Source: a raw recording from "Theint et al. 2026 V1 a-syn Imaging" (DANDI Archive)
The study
The authors inject primary visual cortex (V1) of Thy1-jRGECO1a mice with alpha-synuclein pre-formed fibrils, which seed aggregates, or with a control solution, and image the awake mice through a cranial window over the following months to ask how cortical alpha-synuclein pathology affects neuronal activity.

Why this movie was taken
It is one of many recordings, from several mice and time points, of spontaneous and visually evoked activity. This one is mouse 758, awake, head-fixed, facing a black screen with no visual stimulus, 5 months after injection; the file does not say which injection it received. One imaging plane in upper-layer V1. Left: jRGECO1a fluorescence, a red calcium indicator that brightens when neurons and their processes fire; it does not report aggregates. Right: same field, dF/F against each pixel's 30th percentile, black 0% to white +64%; faint flickering grain is photon noise. Pixels 1.1 µm, each panel about 410 µm wide. The 59.6 s excerpt (150 frames, 0.4 s apart) averages 4 raw frames (10 Hz) per frame. Frames were rigidly aligned; motion in depth remains. Orientation may be rotated or mirrored. Not chosen for its content; it may be uneventful.

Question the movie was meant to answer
Which cells or processes are spontaneously active without visual stimulation, how often, how strongly, and is activity isolated or shared?

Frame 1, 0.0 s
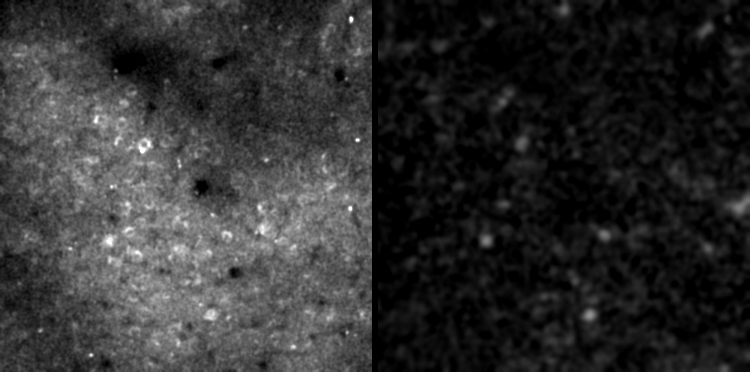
The tissue is upper-layer visual cortex of an awake mouse, where Thy1-driven jRGECO1a labels mainly excitatory pyramidal neurons. Their somata appear as small rings because the indicator fills the cytoplasm and is largely kept out of the nucleus, and the haze between them is neuropil, the mesh of dendrites and axons. The compact dark holes are probably blood vessels cut across, and the broad dim region is probably the shadow of a larger vessel above. The tiny, very bright puncta are probably indicator trapped in lysosomes, known from other jRGECO1a neurons [PMC4846379], so brightness alone does not mean firing.

When a neuron spikes, voltage-gated channels admit calcium, jRGECO1a brightens, and the signal fades as calcium is cleared. In V1 of other Thy1-jRGECO1a mice it halved in 110–180 ms [PMC6181368], so each 0.4 s frame blends spikes and a signal lasting several frames needs repeated firing. With only a black screen in view, firing should reflect recurrent cortical input and behavioural state. The recording asks which cells fire, and whether they fire together.

At this moment activity is sparse: a handful of scattered soma-sized spots stand modestly above baseline, several matching ringed cells, including the brightest ring, while neighbours and neuropil stay near baseline. One frame cannot show whether these transients are rising or decaying, or whether the cells are coupled.

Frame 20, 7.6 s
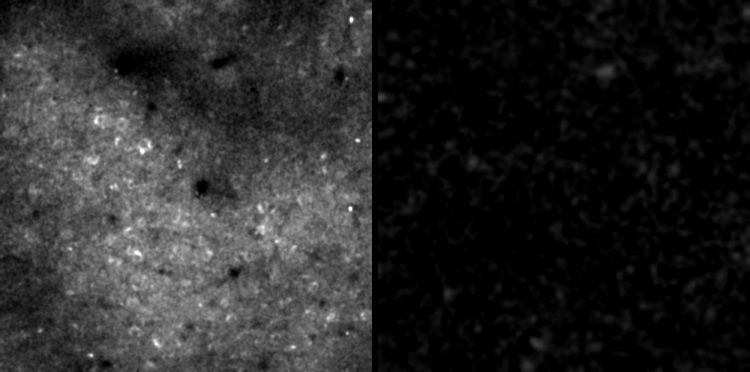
The cortex is firing sparsely, with two brief moments when ten or more neurons are active together. The starting transients are gone by 0.4 s as neuropil sinks, which fast calcium clearance allows. By 1.2 s a different cell lights strongly and a neighbour of the brightest ring rises weakly. At 2.4 s neuropil brightens in one patch to the side of the vessel shadow, probably shared local input.

At 3.2 s three lower somata flare intensely with about nine weaker ones, more than independent firing would be expected to give, and most fade within 0.4 s. The field-wide dimming at 4.0 s leaves the non-reporting puncta and tissue texture unchanged, so it is a neuropil lull.

One cell from 0.0 s fires again from 4.8 to 5.6 s. A partner joins at 5.2 s and stays bright to 6.4 s, longer than clearance allows, so it keeps spiking. A distant cell flares only at 6.4 s.

At 6.8 s about ten somata light together, the brightest a lower-field neuron and a mid-field neuron about 160 µm apart. By 7.6 s the field is near baseline.

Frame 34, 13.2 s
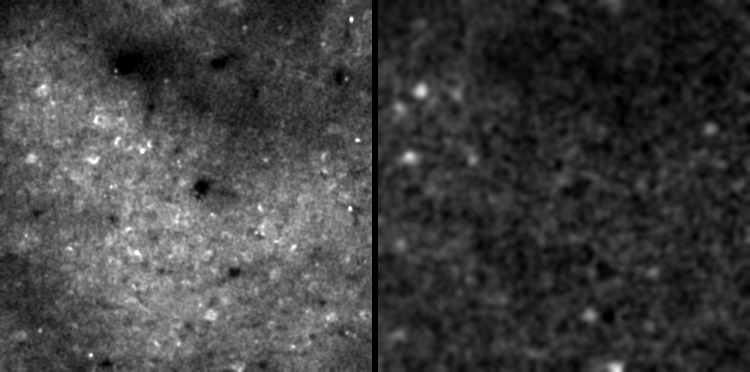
Firing stays sparse and passes between cells, but by 13.2 s several neurons on one side of the field are bright together. At 8.4 s one soma at each of two opposite margins lights up; one of them stays lit from 8.0 to 10.0 s, so it is spiking repeatedly. Another cell brightens by 9.6 s and stays lit at 10.4 s, although the surrounding neuropil has fallen to baseline, so its signal is its own.

At 11.2 s a new soma and a cell at the bottom margin are strongly active. The first is lost by 12.4 s and returns at 13.2 s with several neighbours, a second burst within a loosely shared episode. The bottom-margin cell stays lit throughout, a burst of more than 2 s.

Neuropil rises and falls across the whole field, low at 10.4 and 12.4 s and higher at 11.2 and 13.2 s. Non-reporting puncta and tissue texture hold steady, so this is calcium in processes rather than tissue movement. At 13.2 s it is about 8% above its usual level, and most on the side where the neurons fire, fitting shared input. In other V1 recordings, neuropil fluctuates coherently over at least 200 µm [PMC5519560].

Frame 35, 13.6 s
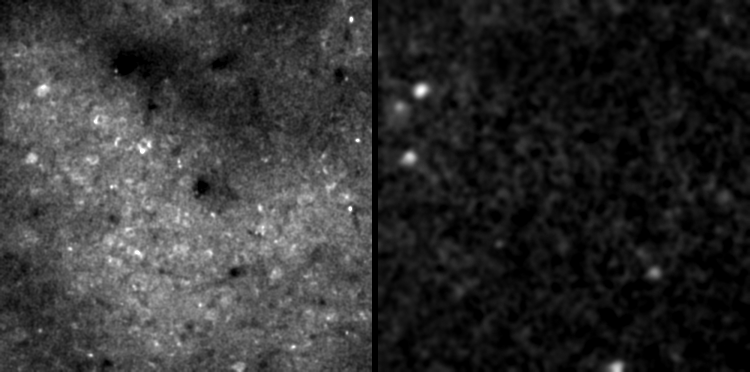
A small group of pyramidal neurons keeps firing while the surrounding neuropil drops back towards baseline, so their calcium signal is their own and not a field-wide rise. Of the cluster that lit together at 13.2 s, the upper soma is now brighter, the lower one stays strong and their dimmer neighbour persists. Lasting through another 0.4 s frame, they are probably still spiking. The bottom-margin cell is also still lit, and a distant soma on the opposite side, faint before, stands out more clearly. The three clustered cells may share local input, but one joint episode does not show coupling.

Other spots from 13.2 s vanish within 0.4 s. They were modest transients, and calcium clearance is fast enough to remove them once spiking stops and the neuropil around them falls. Tissue texture and puncta stay the same, so these cells probably did join a brief shared rise. The sustained cells and the brief ones therefore differ in how long they kept firing, not in whether they fired.

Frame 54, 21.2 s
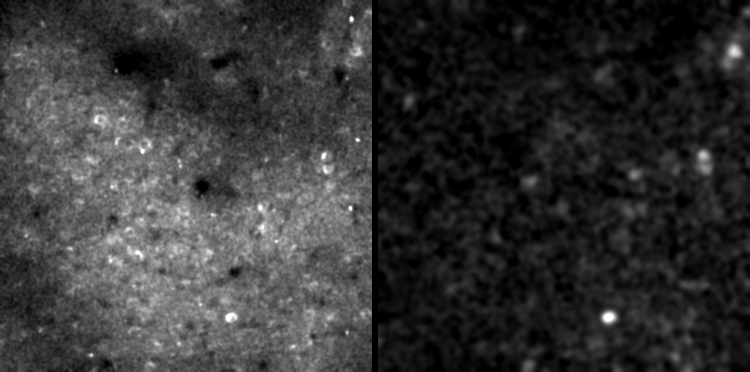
The pyramidal neurons separate, fire together once, drop to near silence and then resume. Of the three cells active together at 13.6 s, the upper stays bright through 14.8 s and fades by 16.4 s, sustained by repeated spikes. The lower is lost by 14.8 s and lights again from 16.8 to 17.6 s, while the upper is quiet; the upper returns at 18.0 s. That alternation weakens the idea of shared local input.

At 18.4 s about twelve neurons light at once, led by the lower-field neuron. It, the mid-field neuron and weaker cells near the lower and bottom margins also lit together at 6.8 s, so this may be a recurring group rather than chance. The first two are still active at 18.8 s.

From 20.0 to 20.8 s almost nothing fires and neuropil is low everywhere. Tissue texture does not change, so this is a real lull. At 21.2 s the lower-field neuron returns strongly and the mid-field neuron weakly. Two adjacent ringed cells and a distant group also brighten as neuropil rises, fitting a broader rise in cortical input or arousal.

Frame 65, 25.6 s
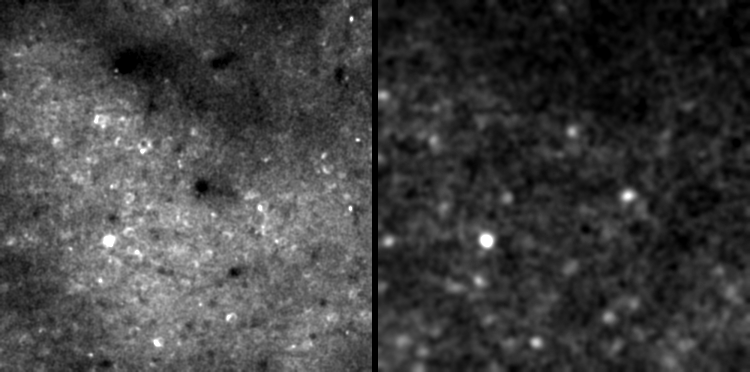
One pyramidal neuron fires two strong, separate bursts. It is intensely lit at 22.0 s, lost in the background by 22.8 s, weak at 23.6 s and strongly lit in the same place again at 25.2 and 25.6 s. The strongest cell from 21.2 s instead fades unevenly to near baseline by 24.0 s. This is slower than calcium clearance, so it probably keeps firing at a falling rate. A margin cell stays bright from 22.0 to 23.6 s, also sustained by repeated spikes, and another soma flares briefly at 24.4 s.

A soma beside the vessel shadow brightens with the intense cell at both 22.0 and 25.6 s, a recurring coincidence that could reflect common input or chance.

Neuropil sinks across the field at 24.4–24.8 s, then recovers at 25.6 s as about eleven somata brighten, more than independent firing would be expected to give. The two adjacent ringed cells and the distant group stay faintly lit through the dip while tissue texture holds steady, so the dip and rebound probably reflect shared input rather than movement.

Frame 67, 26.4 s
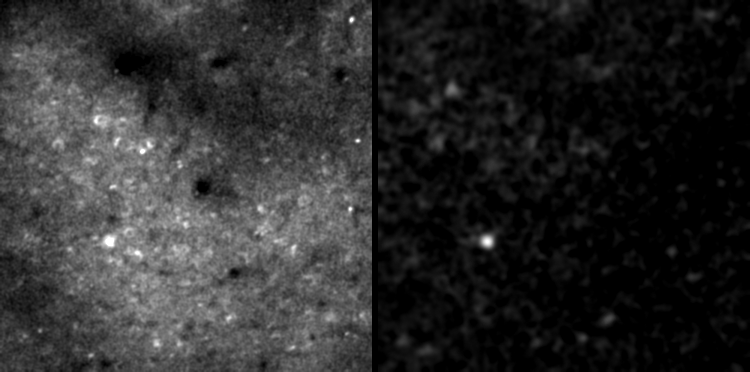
One pyramidal neuron stays strongly active while the signal around it collapses almost to baseline. The brightest soma from 25.6 s remains intense at 26.0 s and is only somewhat weaker at 26.4 s. Calcium would be largely cleared over that time, so the cell must still be spiking, and its persistence as the field darkens shows the transient belongs to that cell. Faint streaks beside it at 26.0 s may be its own dendrites or neighbouring processes.

The second bright soma falls sharply within 0.4 s and is gone by 26.4 s, and the cell beside the vessel shadow fades as quickly. Fast clearance after a brief burst explains both, since the ringed somata and the tissue texture keep their pattern. Neuropil sinks everywhere except the faintly lit upper region on one side, so the fall in input is uneven rather than a uniform shutdown. The neurons that lit together at 25.6 s have mostly stopped firing, while one continues on its own.

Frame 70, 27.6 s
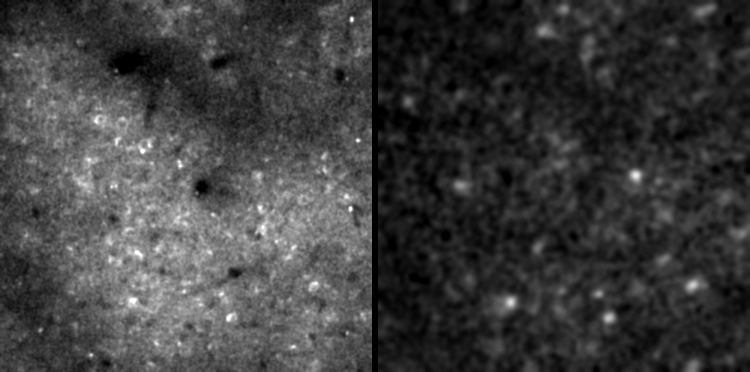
The active set turns over again: the intensely firing neuron falls silent and a familiar group of pyramidal cells lights up. The former weakens at 26.8 s and is gone by 27.2 s, a stepwise fall that fits a last few spikes and then calcium clearance. A soma that flares at 26.8 s, as it did at 24.4 s, is also lost by 27.2 s, fitting a brief burst.

At 27.2 s the lower-field neuron, a neighbour toward the margin and a bottom-margin cell are active, and all persist at 27.6 s. A third lower cell strengthens and the mid-field soma nearer the centre lights up at 27.6 s. The lower-field, margin-ward, bottom-margin and mid-field cells also lit together at 6.8 and 18.4 s, over distances of 100–220 µm. This third joint episode makes common input or recurrent excitation more likely than chance.

Neuropil rises across the field at the same time, fitting broader input or arousal. Puncta dim slightly at 27.2 s, but the tissue texture shows no clear shift in depth, so movement is a weak explanation for the shared onset.

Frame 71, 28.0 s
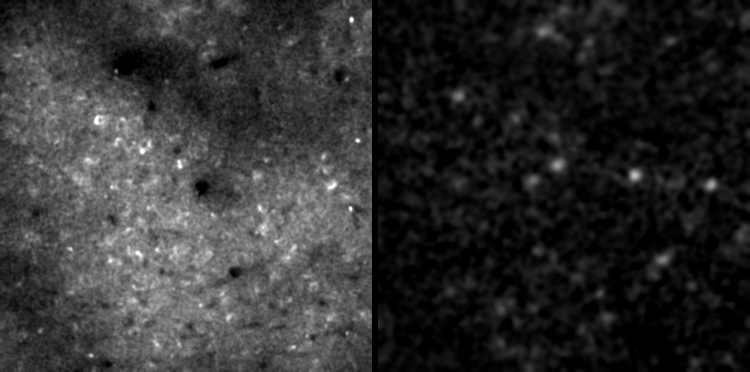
The lower group of pyramidal neurons stops firing together after about 0.8 s of shared activity. The strongest fall to traces within 0.4 s as neuropil drops across the field, which fast calcium clearance allows once spiking ends. The ringed somata, puncta and tissue texture keep their pattern, so the cells have probably not left the plane. A joint ending as well as a joint onset suggests that one transient input, or a short bout of recurrent excitation, drove them.

The central soma, which joined one frame later, stays bright through this change. Its calcium has not been cleared, so it is probably still spiking while the rest are quiet; membership of the group does not fix how long each cell fires.

New somata light up on either side of the central cell, one toward the margin with a newly distinct bright outline. They are probably starting to fire, but one shared onset is weak evidence of common drive.

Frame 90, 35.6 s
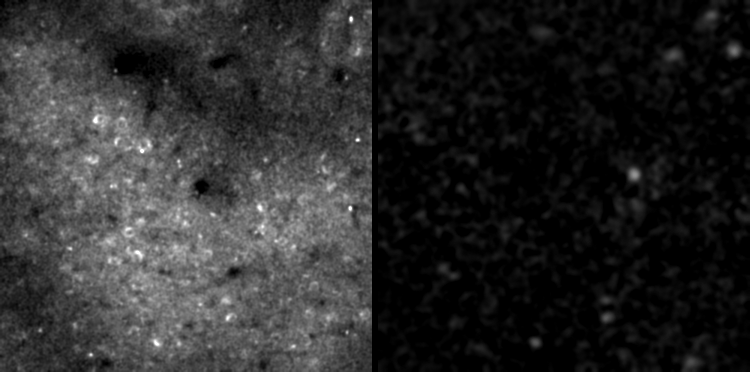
Pyramidal neurons pass through quiet spells and short shared episodes, and several cells return for further bursts. The central soma is lost by 29.2 s, while its former margin-side partner is still lit at 29.2 s and dark by 35.6 s, when the central soma is bright again. That mismatch weakens the case for common drive between them. A neuron near the upper margin is intense from 28.8 s, fades and returns weakly at 35.6 s.

By 30.4 s neuropil is at baseline almost everywhere. At 31.2 s it is high and about eight somata fire, the strongest one of the two adjacent ringed cells. By 32.0 s an isolated soma stands out. Neuropil rises again at 33.2 s without broad somatic recruitment, probably distributed axonal or subthreshold dendritic input.

The neuron that burst at 22.0 and 25.6 s fires again from 34.0 to 35.2 s, which needs repeated spikes. At 35.2 s the lower-field neuron flares with the margin-ward, mid-field and bottom-margin cells, a fourth joint episode of the group seen at 6.8, 18.4 and 27.6 s. By 35.6 s mainly the mid-field cell, which is the central soma, remains bright.

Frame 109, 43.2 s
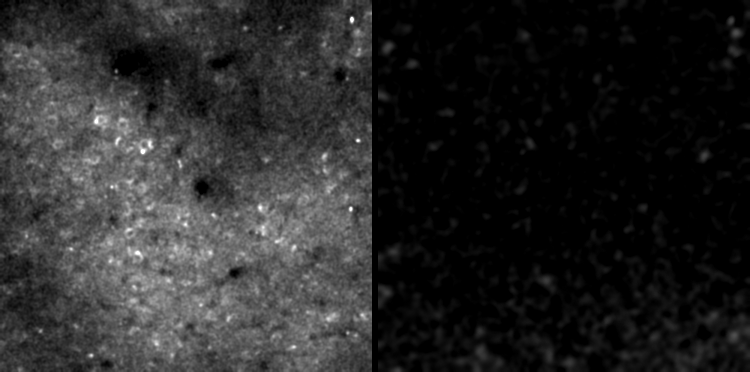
Pyramidal neurons fire in brief shared episodes, each followed by a fall to near baseline. At 36.8 s a few widely separated somata brighten as neuropil rises across the field, including one near the margin with a newly bright outline. By 38.0 s almost all of this is gone. Isolated, mostly weak cells follow, and from 40.8 to 41.6 s almost nothing fires.

At 42.0 s the lower-field neuron fires intensely with the margin-ward, bottom-margin and mid-field cells and another lower neuron, again with raised neuropil. This is the fifth joint episode of the same core group, after 6.8, 18.4, 27.6 and 35.2 s. Their relative strengths change from one episode to the next, but such regular company is hard to put down to chance; shared input, perhaps linked to arousal, or recurrent excitation fits better.

The group weakens at 42.4 s and is gone by 42.8 s, as expected when spiking stops and calcium is cleared. At 43.2 s the somata are at baseline and only low, diffuse neuropil signal remains along the lower field. Puncta and tissue texture are unchanged, so this is a real quiet spell.

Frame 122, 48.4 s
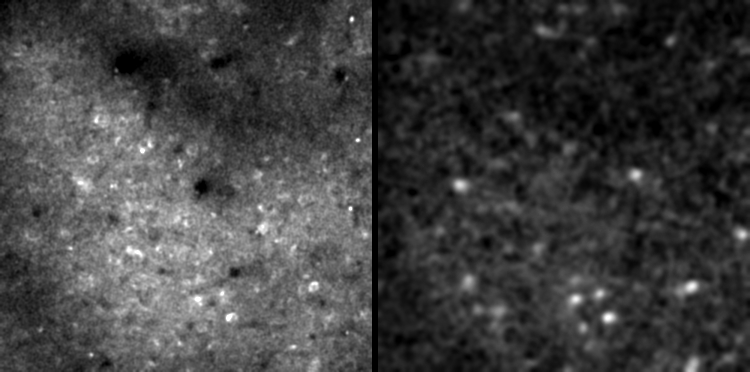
The pyramidal neurons stay mostly quiet for several seconds, then become active in a growing, scattered group. Neuropil rises weakly across the field at 44.8 s and a cell at the upper margin flares, but few somata join. By 46.8 s nearly everything is at baseline. The ringed somata and the vessel branch look much the same through this spell, so the neurons are firing little rather than leaving the plane.

At 47.2 s the lower-field neuron fires strongly with the margin-ward and bottom-margin cells, while neuropil is still low; a cell at another margin follows at 47.6 s. The lower neuron remains bright at 48.4 s, fitting a sustained burst. By then the mid-field cell, close neighbours and distant somata have joined as neuropil rises. This is the sixth time the core group has fired together, now with its lower members leading. Spreading recurrent excitation or a shared arousal-linked input could produce this order. Puncta begin to dim slightly at 48.4 s, so a depth shift may be starting and could add a few apparent recruits.

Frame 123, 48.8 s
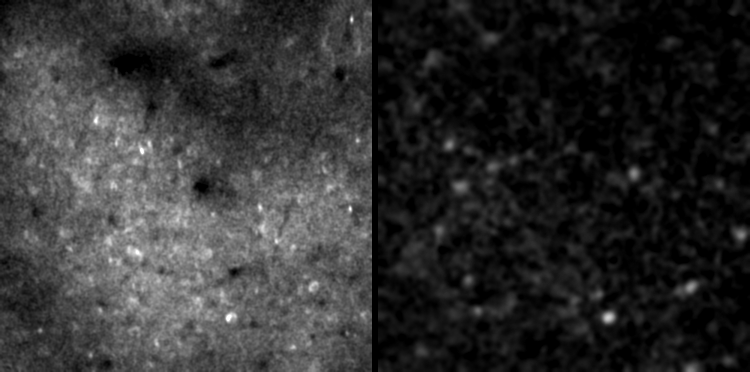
The lower pyramidal neuron carries on with its burst while most of the group that joined it at 48.4 s drops away. It has been bright since 47.2 s, far longer than jRGECO1a takes to decay, so it is still spiking. Its persistence against falling neuropil shows that the signal belongs to the cell.

Its two close neighbours shrink to traces within 0.4 s, and their bright bodies fade from the fluorescence too. Fast clearance after a brief burst could explain this. However, small puncta that do not report firing are stretched in one direction and dimmer than before, so the tissue has also moved and the plane has shifted in depth. Local excitation that spread only briefly and partial loss of these cells from the plane cannot be separated here.

Several distant somata, including two at mid-field and two toward one margin, persist but are dimmer. Their decline fits fading spike trains, although movement may also contribute, so it is not firm evidence of coordinated silencing.

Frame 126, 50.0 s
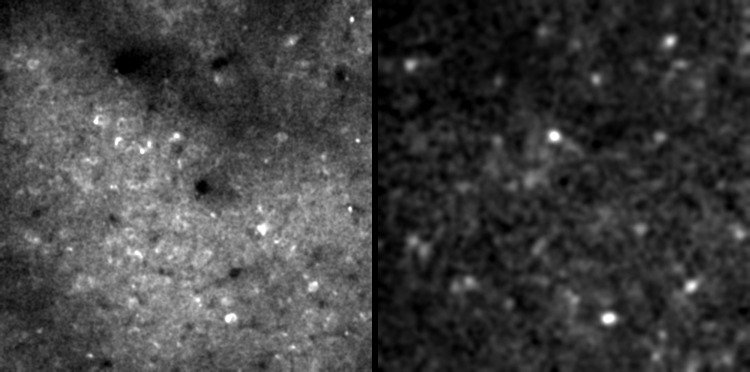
The lower pyramidal neuron is extending its burst, and other scattered neurons become active around it. Its signal strengthens from 48.8 to 49.2 s while most other somata and the neuropil stay lower, then remains intense to 50.0 s. Calcium clearance alone would only dim it, so the cell is spiking continuously.

A soma beside the vessel shadow, barely visible at 49.2 s, is intense by 49.6 s and still bright at 50.0 s, fitting a new burst. The faint streak leaving it may be a dendrite. The lower neuron's margin-side neighbour fades to a trace at 49.2 s, then recovers over two frames. By 50.0 s neuropil is among the highest so far and about sixteen somata are active.

Shared input or arousal could drive this late rise. The plane is still displaced from its earlier depth, so some of these cells may be newly in view. One neuron near mid-field becomes very bright in fluorescence with only modest dF/F: its resting brightness is high, so a bright body alone does not mean strong firing.

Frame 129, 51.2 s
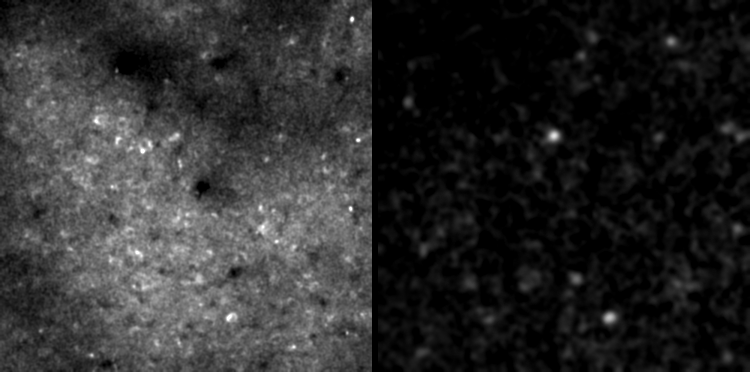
Two pyramidal neurons sustain their bursts while a large recruitment around them peaks in a single frame. The lower neuron and the soma beside the vessel shadow stay intense through 50.8 s, then both dim by 51.2 s without disappearing. Repeated spiking followed by calcium clearance explains this, with the lower cell's burst now spanning about 4 s.

At 50.4 s the mid-field neuron, a soma on the opposite side and a small central cluster light strongly, and about twenty somata are active, the most so far. By 50.8 s the brightest recruits have fallen to less than half. Several were already rising at 50.0 s, and the tissue texture changes little between these frames, so a brief network-wide volley is a better explanation than the tissue shifting and returning. The lower neuron's margin-side neighbour does the reverse, weakening at 50.4 s and returning at 50.8 s, so it does not follow the volley. The plane is still somewhat displaced, which limits comparison with earlier cells.

By 51.2 s neuropil collapses, fitting a loss of shared input, as the plane drifts back towards its earlier depth.

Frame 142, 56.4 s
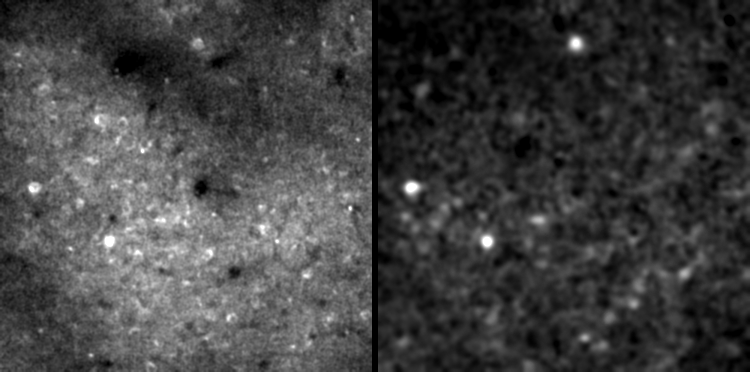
The cortex drops into a lull, fires one brief scattered volley, and then stays mostly quiet until several cells become intensely active. At 51.6–52.0 s only traces remain, including the lower neuron ending its burst. At 52.4 s one lower soma fires strongly with several weaker, widely separated cells, and it is still lit at 52.8 s. Two cells near one side of the field follow at 53.2 s. Individual somata then light up in turn, one at the bottom margin at 54.8 s and another at 55.6 s, over low neuropil. Tissue texture is back to its earlier pattern from 52.4 to 55.2 s, so the quiet reflects low spiking.

By 56.4 s neuropil rises across the field as three well-separated somata flare. One was already weakly lit at 55.6 s and is building a real burst. Shared arousal-linked input could drive this, but from 56.0 s the brightest ring falls below its own baseline, puncta that probably do not report firing fade, and a dark vessel branch reappears. The plane has shifted, so the other two cells, especially the upper one with its newly visible ring, may partly be entering it.

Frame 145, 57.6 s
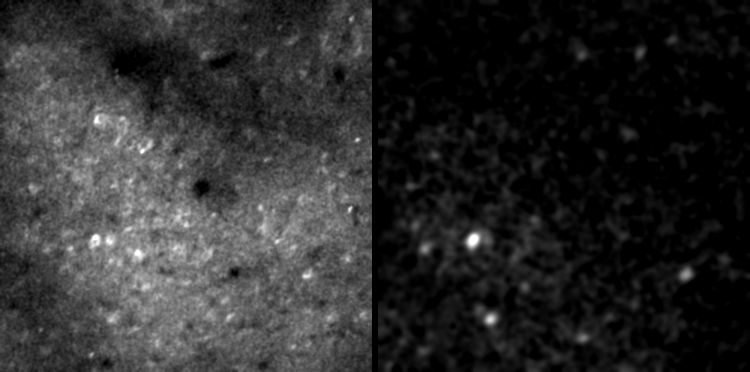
Firing passes between neurons as the three-cell episode breaks up, and one of two adjacent pyramidal neurons outlasts the other. The lower cell from 56.4 s, the one that burst at 22.0 and 34.8 s, dims stepwise by 57.6 s while its body stays visible in the fluorescence, as expected when spiking slows and calcium is cleared. Its immediate neighbour, about 14 µm away, appears abruptly at 56.8 s and remains intense, so it is spiking repeatedly. This neighbour had no visible body in the earlier plane, so its previous activity is unknown. Local excitation could link them, but one such sequence does not show coupling.

The upper soma halves by 56.8 s and fades further, which clearance explains; the plane stays displaced, so it has not simply moved back out of view. The margin cell stays bright to 56.8 s and then declines, consistent with a longer burst. A distant soma peaks at 56.8 s and then persists more weakly, while a lower cell strengthens over the same period.

By 57.6 s neuropil has sunk, most on the side away from the active pair. The tissue texture is no more displaced than at 56.4 s, so uneven loss of input is the likelier reason.

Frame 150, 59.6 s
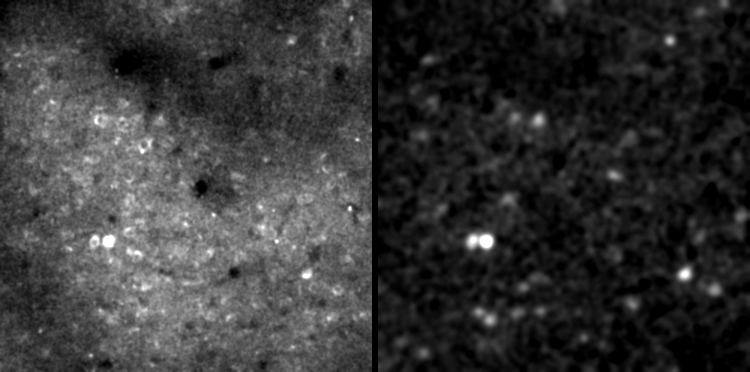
Two adjacent pyramidal neurons now burst together, stopping and restarting in step. The persistent cell is intense at 58.0 s and its neighbour, which had faded by 57.6 s, is relit more weakly. Both fall to traces at 58.4 s, both are strong again at 58.8 s, and both stay very bright to 59.6 s. Their shared pause and restart fits common input, although their earlier onsets were staggered, so neither consistently drives the other.

At 58.4 s nearly the whole field goes dark for one frame and then recovers. Spiking that stops for a few hundred milliseconds could do this, because jRGECO1a clears fast. The plane is displaced throughout, but no more at 58.4 s than in the frames around it, so a brief field-wide lull is likelier than a jump in depth.

A soma near the pair peaks at 59.2 s and fades, fitting a brief burst, and a curved streak brightens in the lower field, perhaps a dendrite. A distant soma toward one side strengthens and persists. Two upper somata appear only at 59.6 s. The plane is farthest from its usual depth at 59.2 s and partly returns by 59.6 s, so they may be entering it.

